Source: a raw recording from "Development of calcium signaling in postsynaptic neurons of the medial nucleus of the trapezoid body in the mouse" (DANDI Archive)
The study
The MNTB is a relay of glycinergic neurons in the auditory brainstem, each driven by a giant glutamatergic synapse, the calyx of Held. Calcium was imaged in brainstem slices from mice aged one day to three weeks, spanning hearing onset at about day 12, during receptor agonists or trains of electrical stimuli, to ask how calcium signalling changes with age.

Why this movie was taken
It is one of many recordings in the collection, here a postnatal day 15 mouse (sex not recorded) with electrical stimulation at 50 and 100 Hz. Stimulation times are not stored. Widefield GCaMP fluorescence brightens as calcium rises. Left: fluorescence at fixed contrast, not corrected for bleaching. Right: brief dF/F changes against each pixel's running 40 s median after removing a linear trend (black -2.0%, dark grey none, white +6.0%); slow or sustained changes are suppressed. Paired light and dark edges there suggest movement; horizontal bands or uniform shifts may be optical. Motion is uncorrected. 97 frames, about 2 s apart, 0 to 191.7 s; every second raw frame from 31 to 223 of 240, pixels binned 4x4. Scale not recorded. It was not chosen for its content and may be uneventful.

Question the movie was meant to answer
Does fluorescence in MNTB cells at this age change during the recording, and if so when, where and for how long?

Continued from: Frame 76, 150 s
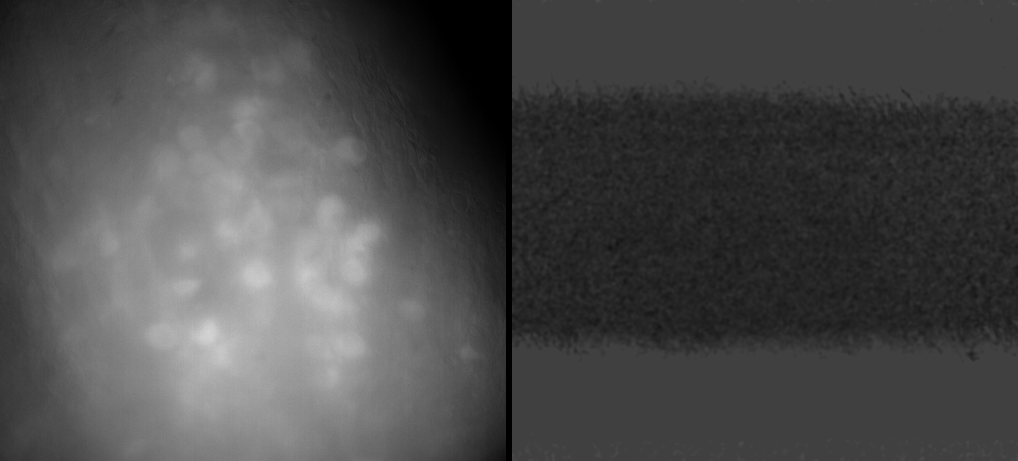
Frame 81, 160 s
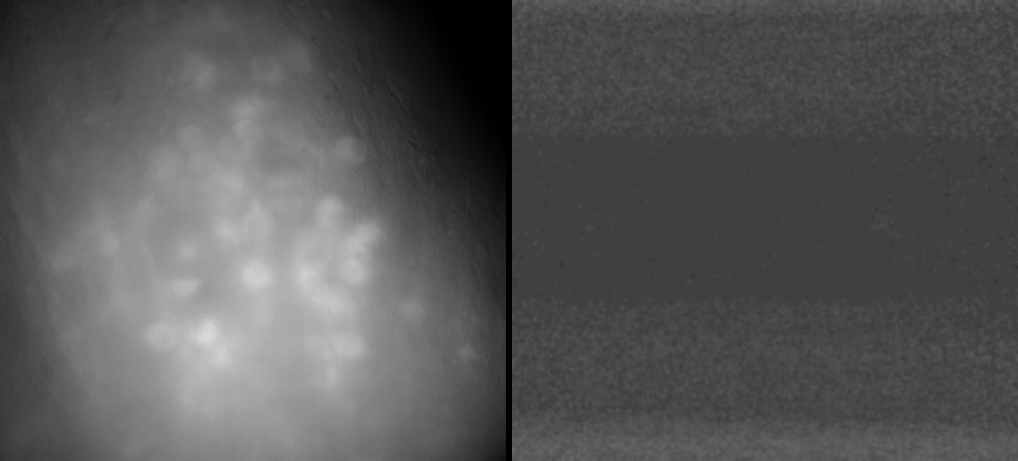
The MNTB principal neurons still show no calcium transient as light continues to return to the nucleus. The raw signal in the soma cluster, 3.5% below its 130 s level at 150 s, regains 0.4 to 0.8% per sample until 154 s and levels off about 2% low by 156 s. Flanking fibres and distant tissue follow by nearly the same fraction. The slightly faster step at 150 to 152 s is shared by every region and does not fade afterwards, unlike the response to a train, so it is probably recovering light. The bright lower neuron, the half-moon-shaped soma and the lateral cluster keep their brightness relative to their surroundings to within a few tenths of a per cent, so no strong calcium load has been added to particular cells.

The nucleus reaches its local median at 152 s while still dimmer than before the loss of light, because the median has itself fallen. The flat middle carries almost no pixel noise for the same reason, and small calcium changes could vanish there in the brief-change signal. The slight straight-edged brightening at both ends is again optical.

A faint light sliver on the outer side of the lateral cluster at 160 s is more likely slight movement than calcium entry, since it fills no soma.

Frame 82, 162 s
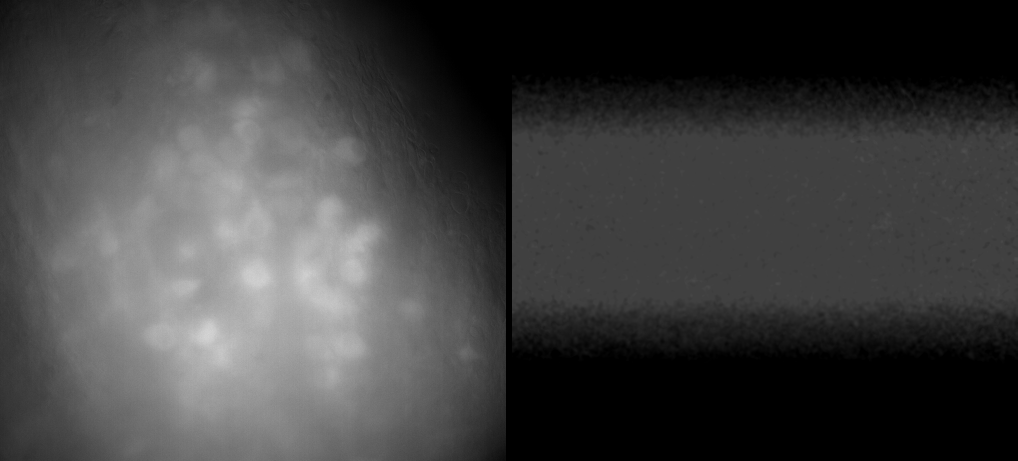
The MNTB principal neurons show no calcium response as fluorescence falls again at both ends of the nucleus, within one 2 s sample. Toward those ends, dF/F drops to or below −2% along straight fronts that cross somata, neuropil, flanking fibres and the dark corner outside the tissue. Calcium clearance or synaptic depression should instead vary between neurons and follow their outlines. A recurring mismatch between illumination and camera readout is therefore likelier, as at 84 to 88 s. The raw signal also dims toward the ends, while the bright lower neuron, the half-moon-shaped soma and the lateral cluster keep their shapes and relative brightness.

The middle of the nucleus stays at its median but remains almost noise-free, so small calcium changes there could still be hidden and its flatness cannot prove rest. No soma gains obvious raw brightness, which argues against a strong train response, although the falling light could mask a change of a few per cent toward the ends.

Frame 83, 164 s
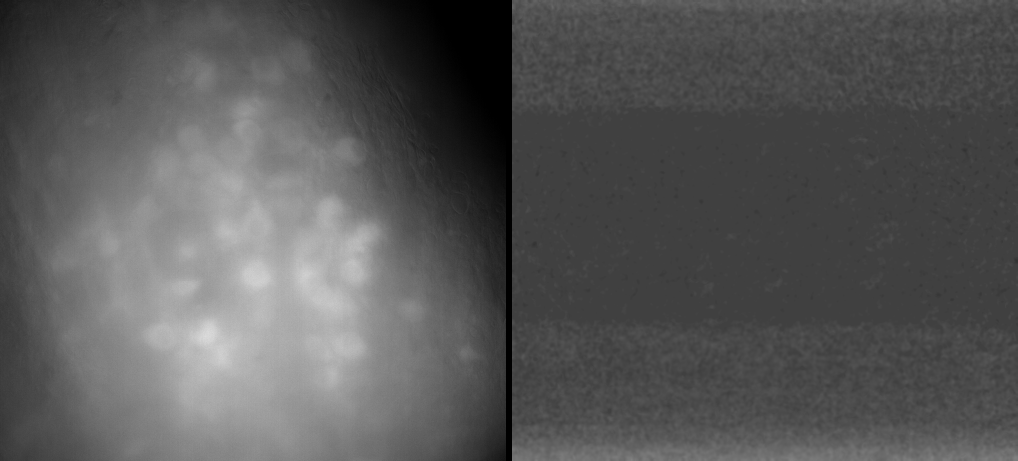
The MNTB principal neurons still show no calcium response as fluorescence at both ends of the nucleus rebounds within one 2 s sample. From at or below −2% at 162 s, dF/F rises to slightly above the median, most strongly at the extreme margins. Somata, neuropil, flanking fibres and the dark corner outside the tissue recover together along straight fronts, with almost no raw change in the middle of the nucleus. Calyx-driven calcium entry may brighten neuropil as well as somata, but it would not stop at straight lines across the nucleus, so this is almost certainly the same illumination or readout fluctuation reversing. The ends are readable again, and no glow remains there as a strong train during the dim sample might have left.

The middle of the nucleus stays almost noise-free, so small calcium changes there could still go unseen. The slightly clearer faint flecks by the half-moon-shaped soma, the bright lower neuron and the lateral cluster fill no soma and probably reflect slight movement. Those cells also keep their relative raw brightness, which argues against a strong selective response.

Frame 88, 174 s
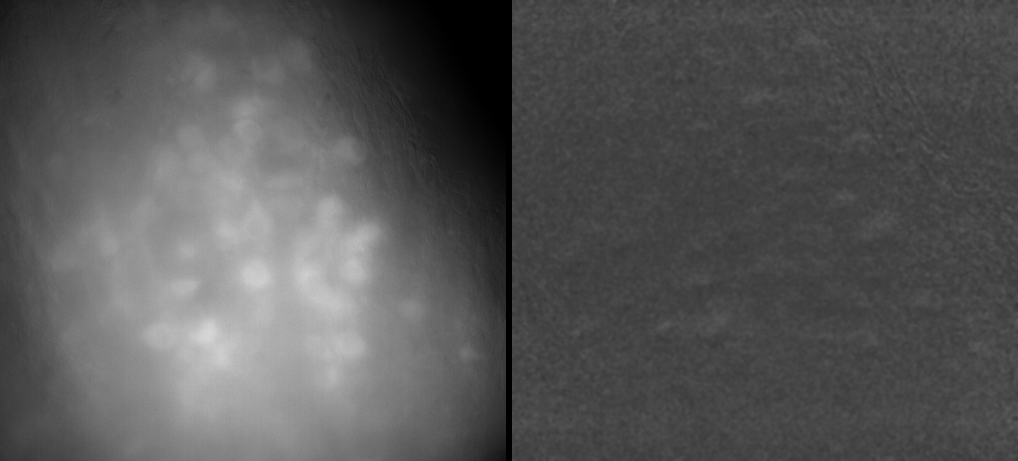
The MNTB principal neurons probably stay near resting calcium while the slice shifts again. Light slivers grow gradually from 166 to 172 s on the same side of many somata, including the bright lower neuron and the outer lateral cluster, some with darker zones opposite. Fine paired edges join them along the lateral fibres at 172 s. A shared direction across cells and axon bundles fits displacement better than calyx-driven calcium entry, which should fill each soma and peak soon after a train.

By 174 s the soma edges soften, leaving patches of about 1% on the lateral cluster, the lower neuron and small lateral cells, while the fibres keep their texture. A slight calcium rise or focus change could contribute to these patches, but neither can be separated from movement.

Pixel noise returns to the middle of the nucleus by 168 s, so its cells are readable again. None shows a strong transient, and raw brightness keeps its pattern.

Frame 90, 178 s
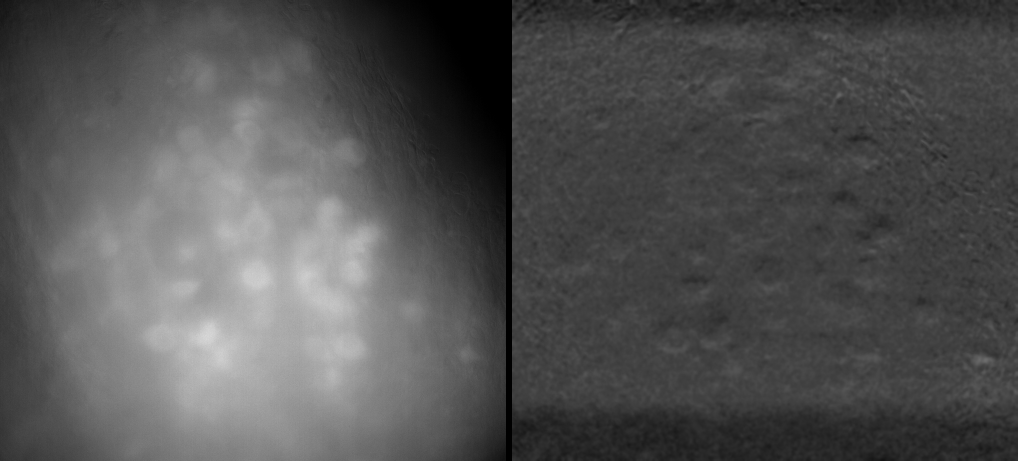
The MNTB principal neurons show no calcium transient from 174 to 178 s; the slice shifts back instead. The faint light patches of 174 s on the lateral cluster and the bright lower neuron are gone by 176 s. By 178 s the same places are dark, with lighter zones on the opposite side of several somata. This reversal strengthens displacement as the explanation and makes a slight calcium rise at 174 s less likely. Calcium clearance should return each soma to baseline, not produce opposed edges across many cells and fibres within one sample.

A small lateral cell brightens by perhaps 1 to 2% at 178 s. The light lies toward its lower side, as in the shifted somata, so movement probably explains it, though a small local calcium rise remains possible.

At 176 s both ends of the nucleus fall to or below −2% across cells and background alike, then largely recover. This optical fluctuation hides small changes there, but no soma-shaped glow follows.

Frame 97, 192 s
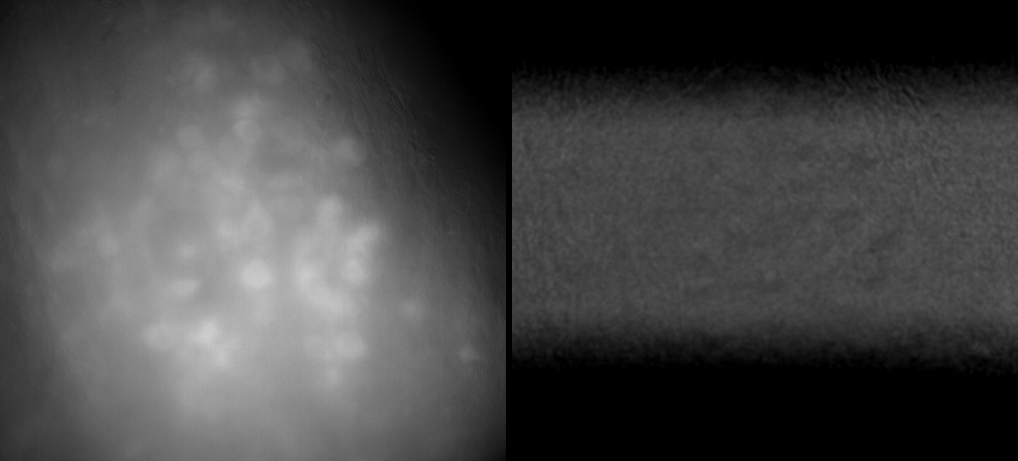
The MNTB principal neurons end the recording without a detectable calcium transient. The slice holds its shifted position through 180 s, then settles: the dark and light edges on the somata and lateral fibres fade at 182 s and are nearly gone by 184 s. At 188 and 190 s the nucleus is almost featureless, with no soma-shaped rise.

The small lateral cell stays bright to 180 s, then fades with those edges. Its light lies along its lower side, as displacement would produce, so this favours movement over a calcium event. The rise in the same cell at 64 to 66 s was different: it was centred on the cell while the slice was nearly still, so that earlier calcium reading remains possible.

At 192 s both ends of the nucleus fall to or below −2% across cells and background, again probably optical. The somata now stand out much less than at the start: the bright lower neuron's excess over its surroundings has roughly halved, and most other cells have faded into the neuropil while a few have gained. Uneven fading with a few gains fits slow focus drift better than calcium clearance. Either no effective train reached these neurons, or brief P15 spikes admitted too little calcium to detect; dim samples and 2 s sampling prevent ruling out small responses.

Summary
MNTB principal neurons are each driven by one calyx of Held. From other work, its glutamate evokes spikes that admit calcium, which pumps, exchangers and buffers then clear; GCaMP reports the balance. After hearing onset NMDA receptors decline and calcium buffers increase (PMC7689866), so trains probably raise free calcium less at P15 than in neonates.

Here two to three dozen somata differed in resting brightness, and none showed a sharp rise and decay. One bright neuron gained almost 1% on its surroundings over the first 20 s, then faded. A small lateral cell brightened by a little under 1% at 64–66 s. The slice shifted by about a pixel or less, notably at 4–18, 36–46, 82–86, 110–130 and 166–182 s. The ends of the nucleus swung up to 5% above median in the first 16 s and dimmed at 30–34, 84–88, 96, 100, 162, 176 and 192 s. At 132 s the whole field lost about 6% in one sample and recovered slowly, levelling off about 2% low by 156 s. These changes were probably optical.

Throughout the movie most somata lost contrast with the neuropil, probably through slow focus drift with some bleaching.

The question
The movie answers partly. Fluorescence changed, but no change can be assigned confidently to calcium in principal neurons. The largest changes cross somata, fibres and the dark corner outside the tissue, with straight fronts or a shared loss of light. Clear, fairly still samples (50–62, 68–76, 98, 188–190 s) show no transient.

Three P7 recordings from the same collection show what a strong response looks like: a jump of about 4–11% within a sample or two, spread over somata and neuropil, fading in about 6–14 s. Two of them share this clip's timing and respond at 92 s. Here the middle of the nucleus changed by no more than a few tenths of a per cent at 90–98 s. The third responds about every minute, which would put a second train near 150 s; the only rise then was shared recovery of light that did not fade. Whether this recording followed that timetable is unknown, so absence of response cannot be separated from absence of effective stimulation. Candidates are one slow change in the bright neuron at 0–20 s and one lateral cell at 64–66 s, both small and unconfirmed. Small or brief responses remain possible because of 2 s sampling, dimming, movement and the running median.

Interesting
1. Somata lose contrast unequally. The bright lower neuron falls from about 10% to 6% above its surroundings, and 20 of 22 measured cells fade, while two gain. Fine texture weakens more among the somata than in the fibres. Focus drift is likeliest (moderate confidence); slow calcium recovery from earlier activity or uneven bleaching could contribute. Repeat with z-stacks, a calcium-insensitive red marker and unstimulated controls.

2. Resting brightness varies widely between neighbouring principal neurons, and some somata have dim centres. The variation is certain, its cause is not: expression, depth, health or resting calcium. Nuclear exclusion of GCaMP would suggest healthy cells, but confidence is low at this resolution. Lifetime or ratiometric imaging with a nuclear stain and viability dye would separate these.

3. The small lateral cell brightens at its centre at 64–66 s, while the slice is nearly still, and along its lower side at 178–180 s, during a shift. The second is probably displacement; the first could be a brief spontaneous calcium event in a stray neuron or glial cell (low to moderate confidence). Faster, motion-corrected imaging with cell-type markers, with and without tetrodotoxin, would test this.

